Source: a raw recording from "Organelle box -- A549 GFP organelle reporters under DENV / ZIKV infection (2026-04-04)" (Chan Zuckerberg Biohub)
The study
Live A549 human lung adenocarcinoma cells, each well carrying one GFP-tagged organelle marker, were imaged in 3D every 6 h on a spinning-disk confocal, either uninfected or exposed to Dengue or Zika virus. The collection allows organelles to be compared across these conditions; for this marker there is one well per condition and nine fields per well.

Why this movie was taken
It is one of the fields of the Dengue well (D5), not chosen for what it shows. Left panel: GFP-tagged PEX3, a peroxisome marker, as a maximum projection that may not span the whole cell depth; gamma 0.7, fixed contrast, brightest parts can saturate. Right panel: label-free phase of the same field, one plane, reconstructed from brightfield. 0.352 µm per pixel. Five frames, at 0, 6, 12, 18 and 24 h after the first; filming began a few hours after virus was added, exact delay and dose not given. No channel reports which cells are infected. Cells can move, divide or detach unseen between frames. Bleaching, drift and focus are uncorrected. Fields of one well may overlap and are not independent replicates.

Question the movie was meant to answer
Do the amount, brightness or distribution of the PEX3 signal, or the shape and number of the cells, change over 24 h in the Dengue-exposed well, and does any change differ from the uninfected and Zika wells?

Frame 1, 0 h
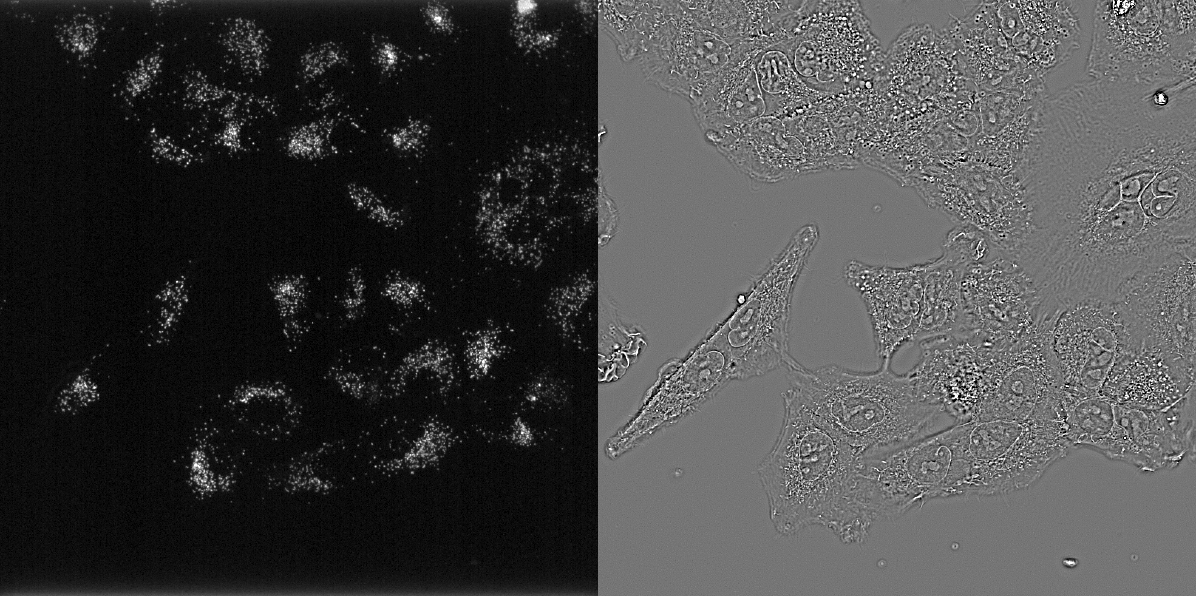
These A549 cells are lung epithelial tumour cells growing in cohesive islands, and their peroxisomes are marked by GFP-PEX3. PEX3 is a peroxisomal membrane protein that docks PEX19, the chaperone delivering newly made membrane proteins. Peroxisomes oxidise very-long-chain fatty acids, break down hydrogen peroxide, help make ether lipids and carry some of the antiviral adaptor MAVS. In other work, flavivirus capsid proteins bound PEX19 and peroxisomes became fewer, weakening interferon induction. The experiment can test whether Dengue exposure brings a similar loss or rearrangement here.

At this first time point, a few hours after virus was added, the population looks largely intact: most cells are spread and attached, with clear nuclei and nucleoli, and open substrate remains for growth or migration. Peroxisomes appear as many separate puncta, gathered beside nuclei or curving around them, as expected for organelles positioned along microtubules. In the spindle-shaped pair, each cluster lies on the outer side of its nucleus. One very large, flat cell, apparently with several nuclei or nuclear lobes, spreads its peroxisomes over a much wider area. Brightness differs between cells, probably reflecting expression and thickness; nothing here identifies infected cells. This is a baseline within the exposed well, not an uninfected state.

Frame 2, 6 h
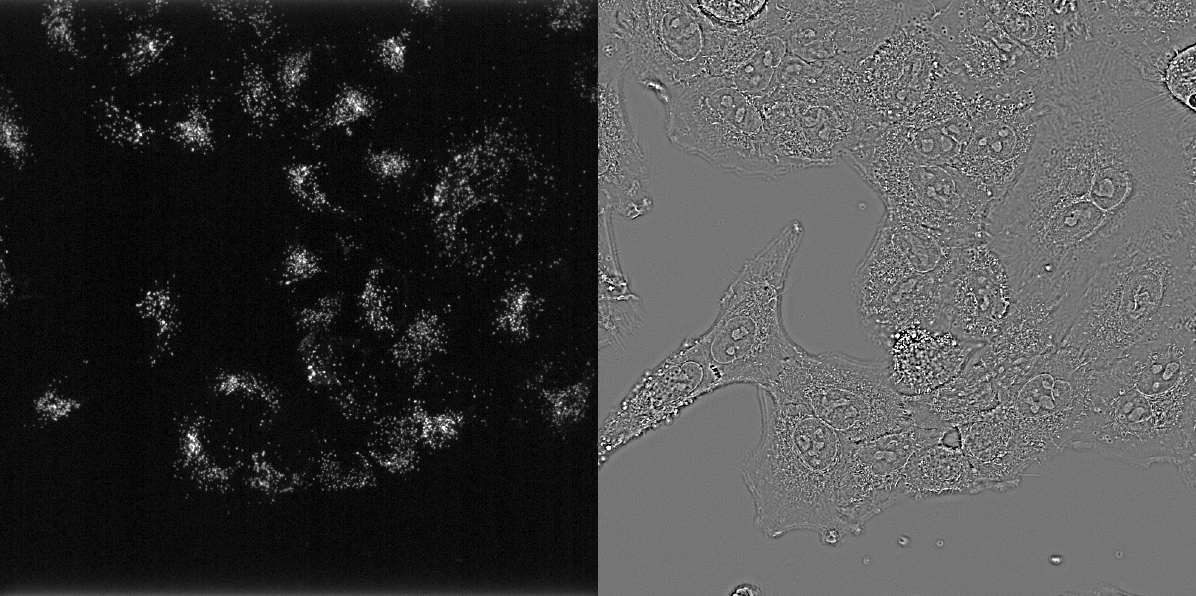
The epithelial island is remodelling its edges while most cells keep their peroxisomes. The spindle-shaped pair has broadened its contact with the lower island, and neighbouring cells have closed the small gap at the junction of the two cell groups. The outer cell of the pair now blebs: small round, refractile beads stud its margin, although it stays spread and keeps a dense PEX3 cluster. Blebs form where membrane parts from the actin cortex; in other cells they occur in healthy as well as dying ones [PMC6414319], so they need not reflect virus.

PEX3 puncta remain numerous, separate and mostly beside nuclei, giving no sign of population-wide peroxisome loss. The very large cell still disperses its peroxisomes widely around what now look like two nuclei, with a few brighter spots along one side.

One granular cell, already granular at 0 h, is more compact and packed with vesicle-like bodies. Its puncta are sparse, a few large and bright, over a faint haze. Stress, peroxisome clustering or turnover is plausible; autofluorescent lysosomes or thickness could contribute. Infection cannot be assigned. Rounded cells at the field edges could be dividing or detaching.

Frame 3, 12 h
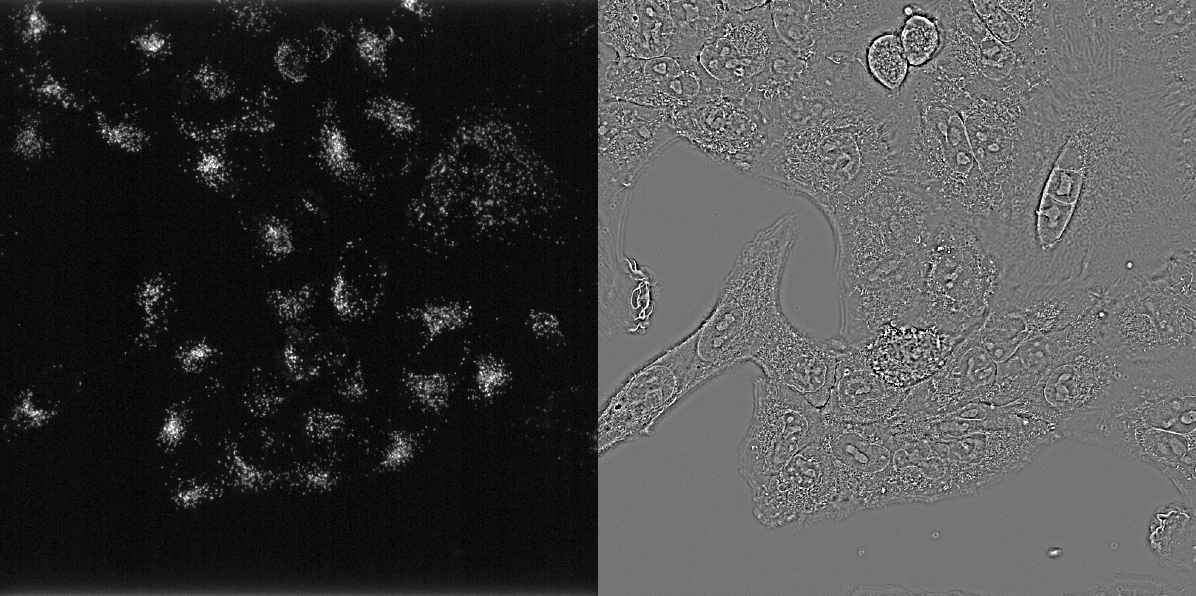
The population is still growing and crowding, with little sign of a general response to virus. Two rounded, touching cells in the upper island are probably fresh daughters, though paired detaching cells are possible. Both carry PEX3 puncta, dimmer in one, fitting peroxisomes shared between daughters.

Most cells keep numerous separate puncta beside the nucleus, so wholesale peroxisome loss is not evident. The outer spindle cell has lost its blebs and stretched smooth again with its PEX3 cluster intact, so its blebbing was reversible. The granular cell persists; its large bright spots have given way to an arc of mostly ordinary puncta, which weakens the reading of rapid death. The giant cell spreads its peroxisomes more evenly. In place of its two separate nuclei lies a taut, spindle-shaped body with two nucleus-like compartments. Puncta surround this body and are sparse inside it, and no second PEX3 cluster matches it, which favours its own nuclei pressed together over a narrow cell lying on top.

Two thin, flat cells at the field margins have crumpled edges. These are probably ruffled or folded lamellae, which carry few peroxisomes, and not dead bodies.

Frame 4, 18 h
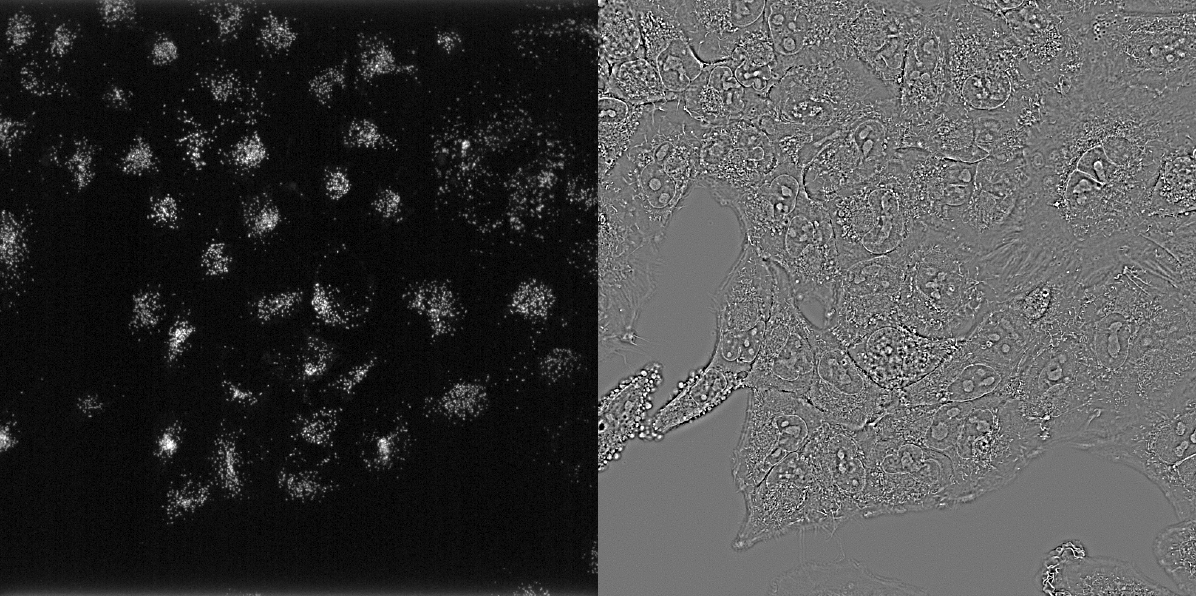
The epithelium keeps growing and closing ranks. The bay between the islands has narrowed: the upper cell of the former spindle pair appears to have joined its free tip to the upper island and now bridges the edge. PEX3 clusters are somewhat more numerous, through division and probably some cells entering the field. The rounded pair in the upper island is gone without obvious remains there, which favours daughters that respread. Below that site, two neighbouring cells carry compact, similar clusters and may be recent daughters.

Peroxisomes stay numerous and separate, so population-wide loss is still not evident. The granular cell has flattened among its neighbours, showing its nucleus, and keeps its puncta, further weakening the death reading. In the giant cell, the taut spindle has been replaced by broader, creased nuclear compartments within a region largely free of puncta. Its peroxisomes are patchier than at 12 h, with a few bright spots like those at 6 h, so their clustering fluctuates.

At the free edge, where the outer spindle cell lay, two shortened cells bleb vigorously, one with few puncta. A second bout of blebbing, respreading after division or stress could explain this; infection cannot be assigned.

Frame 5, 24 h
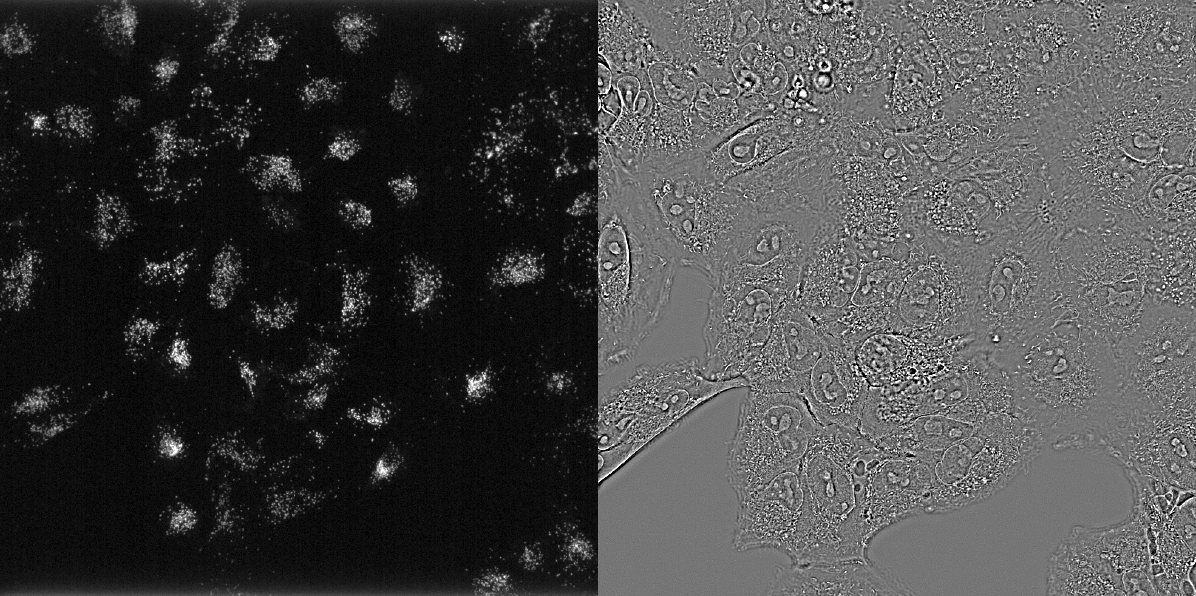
Most of the population ends the day attached, crowded and still closing gaps, with numerous separate perinuclear peroxisomes. Cells now cover nearly nine-tenths of the field, having advanced into the bay between the islands, while the lower island touches a cell beyond its tip and a neighbouring group expands.

Where two blebbing cells lay at the free edge, two long, smooth, stretched cells now carry abundant PEX3 puncta. If these are the same cells, blebbing has reversed a second time here, arguing against death and lasting peroxisome loss; replacement by migrating cells is possible.

The granular cell stays spread: its round nucleus is now plain, with granular cytoplasm, a few dark vacuoles and many puncta beside it. The giant cell shows two adjoining nuclei, one with a creased border, and its peroxisomes surround but spare both. This supports a multinucleate cell whose nuclei shift and deform, although an overlying cell at 12 h is not excluded. Its puncta remain patchy. One cell near the centre has sparse, faint puncta, while another nearer the lower island's edge has a tighter cluster.

Round refractile bodies in the upper island suggest vacuolation or cell death, cause unknown. Any Dengue effect on peroxisomes is therefore subtle, confined to some cells or absent.

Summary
These A549 cells form cohesive, motile epithelial islands. PEX3, which docks PEX19 to bring in membrane proteins, marks peroxisomes that handle lipid and peroxide metabolism and, in other work, carry antiviral MAVS. At 0 h most cells were spread, with many separate puncta gathered beside their nuclei, probably held there by microtubules; one giant cell dispersed its peroxisomes widely. By 6 h the cells had widened their contacts and closed a small gap, and one spindle-shaped edge cell blebbed; it was smooth again by 12 h. At 12 h two rounded, touching cells, probably daughters, both carried puncta; by 18 h they were no longer rounded there, consistent with respreading. From 12 to 24 h the islands merged and filled much of the bay, while PEX3 clusters became more numerous, through division, entry into the field or both. A granular cell compacted, then flattened to show its nucleus, and kept its puncta. Two edge cells blebbed at 18 h; long, smooth cells occupied that place at 24 h. Refractile bodies at 24 h suggest local death or vacuolation, cause unknown.

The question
Partly. Cells covered about 66% of this field at 0 h and 88% at 24 h. Most kept separate, perinuclear puncta throughout. PEX3 signal per cell-covered area changed little (+9%), as did puncta density (-6%), so total signal rose mainly because cells covered more of the field. A second Dengue field agreed (-8% and -11%; coverage 64 to 91%). Two uninfected fields began at 58-62% coverage and were filled by 24 h; their signal per area rose 14-17% and puncta density 9-17%. Two Zika fields went from 63 and 77% to 92 and 98%, with small falls in both measures. No well therefore shows wholesale peroxisome loss. The Dengue fields spread more slowly than the uninfected ones and lacked their slight gain in PEX3, but with one well per condition, different crowding and unresolved overlapping puncta, this is a hint and not a Dengue effect. Loss in a minority of infected cells, or a modest general loss, cannot be excluded. Blebbing and ruffled edges also occur in uninfected cells. In other work Dengue capsid lowered peroxisome number in A549 cells, but for the Zika capsid PEX19 binding was not essential for this [PMC8874546].

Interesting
1. The giant cell's nuclei are separate at 6 h, appear pressed into a taut spindle at 12 h, creased at 18 h and paired again at 24 h, and its puncta largely avoid them. It is probably multinucleate, with nuclei deformed by cytoskeletal force; an overlying cell at 12 h is less likely. Its peroxisomes have bright spots at 6, 18 and 24 h but are more even at 12 h, so clustering fluctuates and does not build steadily. DNA, tubulin and membrane labels with frequent 3D imaging would test the cause.

2. Blebbing at the free edge appears at 6 h, is gone at 12 h, returns at 18 h and is gone at 24 h, while PEX3 puncta persist there. The first bout reversed in what looks like the same cell; the second is less certain because cells could have divided or been replaced. Blebbing uninfected cells argue against a virus-specific cause. Imaging every few minutes with a death dye, and viral-antigen staining afterwards, would decide.

3. The granular cell had a few large PEX3-bright spots at 6 h but mostly ordinary puncta from 12 h. Transient peroxisome clustering or pexophagy is possible, as is lysosomal autofluorescence; confidence is low. A second peroxisome marker, LAMP1, LC3 and untagged controls would separate these.

